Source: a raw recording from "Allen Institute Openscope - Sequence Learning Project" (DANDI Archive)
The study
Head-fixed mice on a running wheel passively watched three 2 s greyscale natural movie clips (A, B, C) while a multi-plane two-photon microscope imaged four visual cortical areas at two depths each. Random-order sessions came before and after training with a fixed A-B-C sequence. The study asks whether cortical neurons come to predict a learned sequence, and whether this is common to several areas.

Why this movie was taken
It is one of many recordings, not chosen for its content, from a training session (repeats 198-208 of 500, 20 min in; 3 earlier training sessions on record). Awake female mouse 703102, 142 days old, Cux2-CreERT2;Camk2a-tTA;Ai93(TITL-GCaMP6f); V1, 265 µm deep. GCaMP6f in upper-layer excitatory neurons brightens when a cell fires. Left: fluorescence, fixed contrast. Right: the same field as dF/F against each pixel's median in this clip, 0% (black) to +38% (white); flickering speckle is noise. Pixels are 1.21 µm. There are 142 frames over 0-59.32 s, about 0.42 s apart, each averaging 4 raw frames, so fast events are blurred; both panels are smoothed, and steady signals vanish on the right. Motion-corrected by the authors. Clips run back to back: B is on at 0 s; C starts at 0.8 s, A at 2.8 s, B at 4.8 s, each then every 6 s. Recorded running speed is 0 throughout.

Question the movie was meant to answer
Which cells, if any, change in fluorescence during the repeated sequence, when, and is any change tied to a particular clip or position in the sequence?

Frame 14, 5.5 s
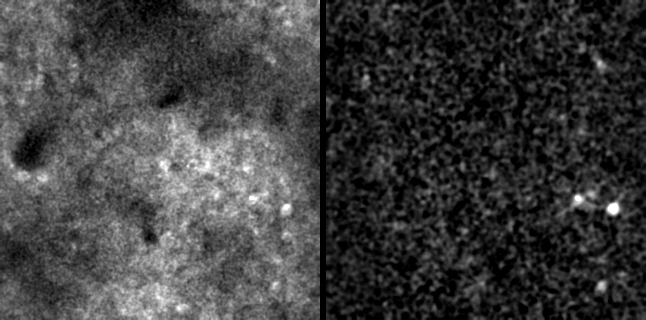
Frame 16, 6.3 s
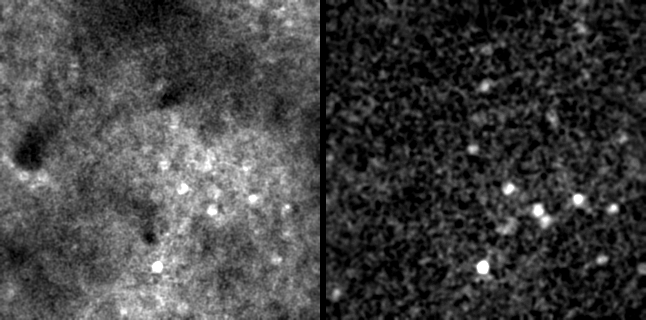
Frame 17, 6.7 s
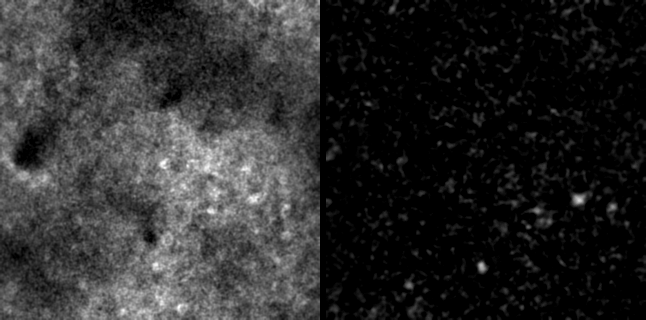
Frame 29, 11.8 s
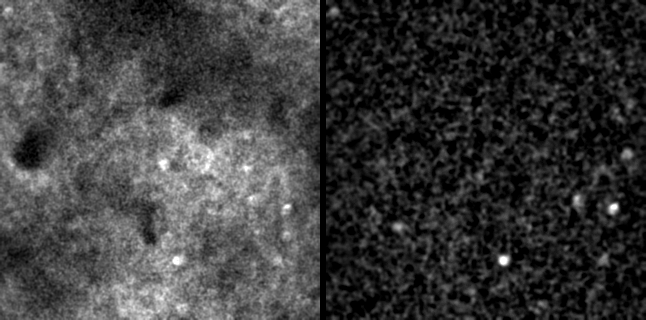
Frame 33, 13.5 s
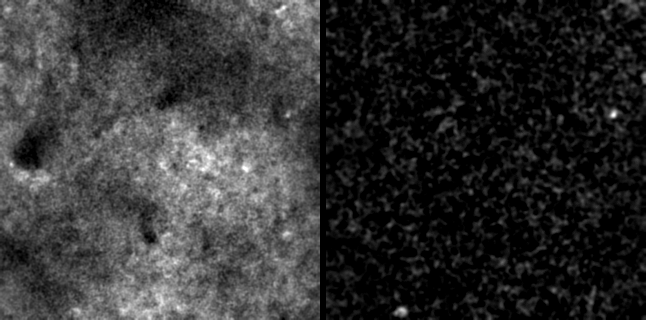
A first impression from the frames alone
Two phase-locked neurons succeed and fail in the same cycles, always about two frames apart. The notes log the lower-right late-C soma at 2.1, 8.0, 14.3, 20.2, 26.1, 50.1 and 56.4 s. They log the vessel-side A-onset soma at 2.9, 8.8, 15.1 (weakly), 21.0, 26.9 and 50.9 s. Each A-onset event follows a late-C event by about 0.8 s. Both cells hit five cycles, miss the three at about 32, 38 and 44 s, then return, so they agree in nine of ten cycles. If hits were independent (seven and six of ten), all six A hits would fall in late-C hit cycles with probability 7/210, about 1 in 30. That figure ignores slow drift and the fact that the pair was picked afterwards. Inference: a slow shared gate (gaze, arousal, or an assembly linking the end of C to the start of A) may control both, so failures may not be independent trial noise. Only ten cycles are available.

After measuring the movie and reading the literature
Two neurons share missed cycles, probably by chance
Two visual-cortex neurons that each fire at their own moment of a repeating film succeed or fail together in nine of ten repeats here, but a match this good is expected by chance when the best of many pairs is picked, so no link between them is shown.

No test run here shows a link between these two cells, and the tests that could decide it, all 500 repeats with gaze and pupil, cannot be run here. What is seen is real. Two upper-layer somata in V1, 267 um apart, each fire at a fixed moment of the repeated A-B-C sequence: one late in C, one just after A begins. They agree in 9 of 10 cycles, with every hit above 3.5 SD and every miss below 1 SD, and peak two frames apart in 6 of 6 joint cycles.

The match is most likely a product of choice. About a dozen regions lock to the sequence in part of the cycles, and this pair is the best of 78. Shuffling each cell's cycles gives a best pair at least as good in 62-67% of cases, and 47-71% when runs are preserved. Over other selection rules P is 0.065-0.98. A detrended correlation remains (0.60-0.66, nominal P 0.07-0.04), but after linear detrending other pairs match better under all eight rules (P 0.38-1.0). Response sizes in joint cycles are uncorrelated, and other locked cells fired strongly in the missed cycles. The constant lag follows from clip locking and is not separate evidence.

In the same field six days earlier, the late-C cell fired late in C in 5 of 10 cycles and the A cell at A onset in 0 of 10. A week later, in random order, the late-C cell answered 5 of 6 C clips whatever came before. It also fired at times in A or B. The A cell's absence may be drift or focal plane, so these sessions say little about the pair.

Several results go the other way. Both cells' contrast dips in the miss block more than in about 95% of static somata, so a small depth shift or lower background firing is open. Event rate was lower then. The A cell fired off-phase at 29-32 s, which would suit a gaze change. One LM movie does contain matched same-phase cells.

Processing: each frame averages four raw frames, so the lag is good only to about 0.4 s, and smoothing cannot couple cells 267 um apart. The one-minute excerpt is the main danger: it leaves ten cycles and one gap, and a shared run is then easy to find.

Unreliable, time-locked movie episodes with variable and partly shared gain are known (nearest PMC8397750). No source paper was found.

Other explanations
(1) Slow gate on a subset of cells, e.g. gaze (about 12%). For: joint loss and return; nominal detrended correlation; A cell fired off-phase at 29-32 s as its locked response was lost. Against: selection-corrected P 0.13-0.98 raw, 0.38-1.0 detrended; hit/miss cycles form no population grouping (separation beaten or equalled by 24% of 84 three-cycle choices). No eye data.
(2) Small depth or focus shift during 31-49 s (about 7%). For: both cells' contrast falls in the lowest 4-5% of 80 somata. Against: image correlation 0.991 with the first 30 s, shift at most 0.25 px, and the A cell was still visible firing at 32.0 s. A fall in small, subthreshold activity would give the same contrast change.
(3) Field-wide arousal loss (about 4%). For: fewer detected events in the miss block (227/min, against 282 before and 394 after). Against: other locked cells hit then (29,84: 8.7, 10.7 SD; 310,215: 12.1, 10.0); running 0 throughout.
(4) Assembly linking the end of C to the start of A (about 2%). For: 0.84 s lag in 6 of 6. Against: clip locking alone fixes the lag; C hit without A in 1 of 7 hits here and 5 of 5 six days earlier (weak if the A cell had no response that day); no amplitude coupling.
(5) Other or mixed (about 5%). Pixel noise or optical crosstalk is excluded for the hits by size, footprint and distance.

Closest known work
Nearest: PMC8397750 (opened in passages), Xia et al. 2021. Same: V1 natural-movie responses are sparse episodes, precise in time, variable in gain; different episodes vary separately, and tensor components capture gain shared by neurons. Differs: many cells, 30 trials a session, weeks. Left as new: only this one pair's nine-of-ten match, which chance accounts for.
PMC8397766 (opened in passages), Marks and Goard 2021. Same: movie-response drift, noise correlations; response gain correlates with pupil size (r 0.31), large eye movements rare. Differs: no sequence training.
PMC4534383 (opened in passages): V1 shared variability as multiplicative gain plus additive offset. Same: general form of a common gate. Differs: gratings, electrodes.
PMC9481246 (opened in passages): similarity between movie repeats depends on pupil change; eye position examined. Differs: population level.
PMC10849505 (opened in passages; abstract): sequence learning and timing violations in V1 layer 2/3; passages seen were methods only.
PMC13738441 (abstract only): fixational eye movements explain nearly all shared V1 variability in marmosets. Supports gaze as a possible gate; other species, flashed images.

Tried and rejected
Field-wide gate: no common loss across locked cells. Population split of hit and miss cycles: not special. Amplitude coupling in joint cycles: none. Detrended coupling: nominal only, lost after allowing for pair choice. Repeated frames: none, minimum frame difference 8 grey levels. Lateral motion: at most 0.25 px. Position error for the A cell six days earlier: no offset within 5 px gave a hit. First locking shuffle put too many cells at its floor and was replaced by hit counts.

